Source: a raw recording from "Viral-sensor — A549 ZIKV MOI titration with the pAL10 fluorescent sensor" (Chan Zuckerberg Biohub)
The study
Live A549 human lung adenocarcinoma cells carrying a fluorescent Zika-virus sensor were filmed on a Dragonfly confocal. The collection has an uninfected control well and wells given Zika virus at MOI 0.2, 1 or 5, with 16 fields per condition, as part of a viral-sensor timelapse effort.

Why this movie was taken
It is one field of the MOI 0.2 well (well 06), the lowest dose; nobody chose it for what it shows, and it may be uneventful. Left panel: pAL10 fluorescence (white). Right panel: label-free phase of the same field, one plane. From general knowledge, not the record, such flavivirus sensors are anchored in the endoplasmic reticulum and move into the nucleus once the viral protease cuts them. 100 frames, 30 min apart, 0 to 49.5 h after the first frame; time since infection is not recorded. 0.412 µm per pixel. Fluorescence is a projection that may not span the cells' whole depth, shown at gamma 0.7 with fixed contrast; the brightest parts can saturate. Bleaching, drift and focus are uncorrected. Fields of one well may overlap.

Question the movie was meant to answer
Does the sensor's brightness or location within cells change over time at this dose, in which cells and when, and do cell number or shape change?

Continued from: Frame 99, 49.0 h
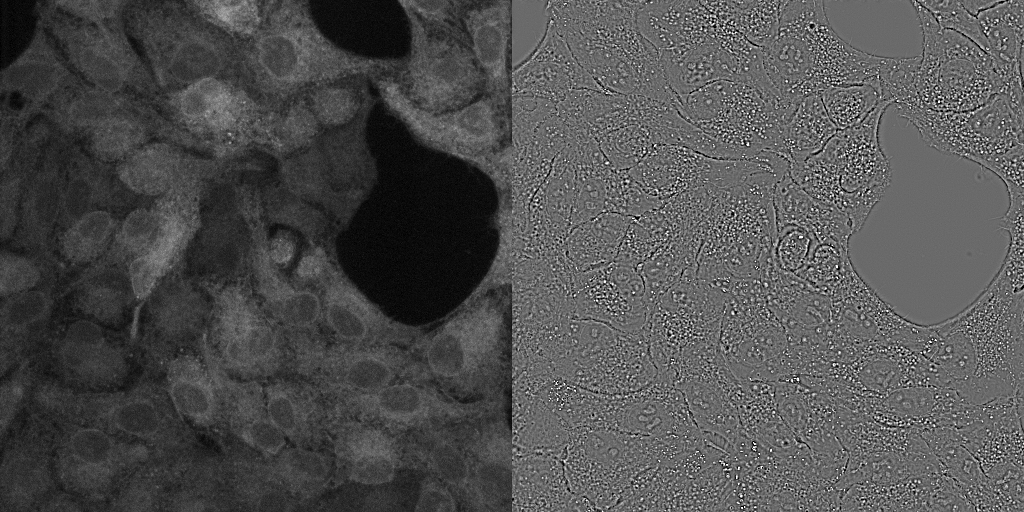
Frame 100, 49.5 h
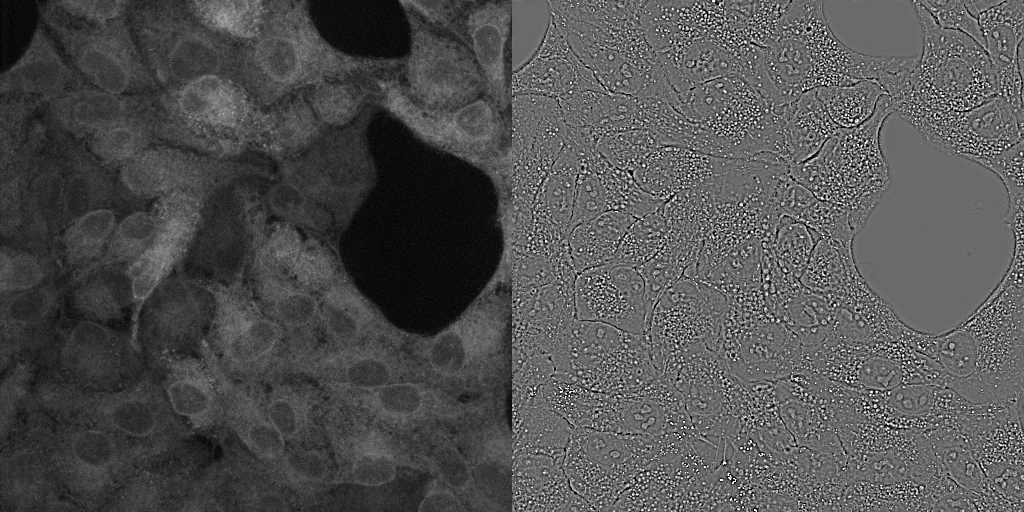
The front's newest daughters re-attach within half an hour, which settles their fate as division rather than death. The two small round cells that replaced the compact bright cell flatten, fill the dark space around them and press against each other and their neighbours. Their sensor still looks nearly uniform, as expected so soon after mitosis, so it is not evidence of cleavage. A dim cell just above them now shows a rimmed, darker nucleus. The front also zips up the narrow upper notch of the large hole, while the hole's lower edge yields slightly, probably as cell tension is redistributed. Deeper in the sheet, a tiny gap with radiating fibres suggests a strained contact.

Over 49.5 h, this field shows growth, migration and gap closure, with no convincing lasting sensor entry into nuclei. Released sensor is obvious when it occurs: in a field given MOI 1, many nuclei become solid and much brighter than their cytoplasm, and another field of this same well has two such cells. This field instead resembles the uninfected controls, including their late dimming. Probably no cell here reached detectable protease activity, which fits the low dose, but infection below the sensor's reach or begun late cannot be excluded.

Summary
These A549 cells carry a Zika sensor held on the ER. From general knowledge, viral protease should free its fluorescent part to enter the nucleus. At 0 h the sensor marked the ER mesh and nuclear rims around darker nuclei. That pattern persisted in most readable interphase cells to 49.5 h.

The main activity was growth and migration. The upper island loosened by 4.5-6.5 h, then regrouped by 10 h. The islands knitted together around 14.5 h and formed a continuous front by 23 h. Divisions recurred from 2.5 h to 49 h: cells rounded on retraction fibres, lost nuclear exclusion as the envelope probably opened, then split and respread. Small gaps opened as cells rounded or pulled, and neighbours usually closed them. Transient bridges at 31.5 and 35 h were followed by a broader junction with the opposite island from 40.5 h. By 49.5 h, a crowded sheet surrounded the remaining large hole.

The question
The movie answers most of this for one field. Sensor location changed transiently around mitosis, as in the compact central cell at 11-12.5 h and a front cell at 47-48 h. The central cell's daughters were hazy at 14.5-19 h but clear by 20.5 h; a bright-centred interior cell at 24-26 h had a darker nucleus beside heaped ER. No interphase cell showed convincing, lasting nuclear gain, although thick cells were sometimes unreadable. Other fields show that the readout works: at MOI 1, several nuclei were much brighter than their cytoplasm by about 20 h and about a dozen by 36-42 h. Another field of this well had one such cell by about 35 h and a second from about 42 h. Two uninfected fields showed none that lasted.

Typical sensor brightness in cells fell by about a quarter from 34-38 h to the end. Uninfected fields fell by about a fifth, so bleaching, growth or another shared cause is likelier than infection. Readable nuclei rose from about 25 to about 45 by eye, and the area covered by cells doubled from about 44% to 89%, through division and spreading, with some cells perhaps entering the field. Shapes changed through migration, division and crowding, without clear death. Detectable protease activity was therefore probably absent here; infection without detectable cleavage would need a viral stain.

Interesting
1. Coarse refractile granules ringed nuclei in the lower island at 0 h and had almost gone by about 42 h, while finer granules became widespread by 49.5 h. Coarse granules also declined in two uninfected fields, so this need not be viral. They could be lipid droplets, lysosomes or vacuoles being consumed or diluted. I am fairly sure of the change, unsure of identity or cause. Lipid and lysosome dyes in matched control and infected wells would test this.

2. Some dim interior cells kept heaped ER beside an off-centre nucleus, clearest from 27 to 36 h. Flaviviruses gather ER beside the nucleus for replication (PMC10754076), but uninfected cells in this experiment also show such heaps, so ordinary ER organisation is the simpler reading. I am confident of the arrangement, not of a viral cause. Staining for double-stranded RNA, NS3 and ER, with optical sections, would separate these.

3. One bright front cell stayed compact from about 32.5 h until it divided by 49 h. This could reflect weak adhesion, crowding or a prolonged G2 phase. I am moderately sure it is one tracked cell, and unsure of the cause. A cell-cycle reporter, adhesion markers and traction measurements would help.

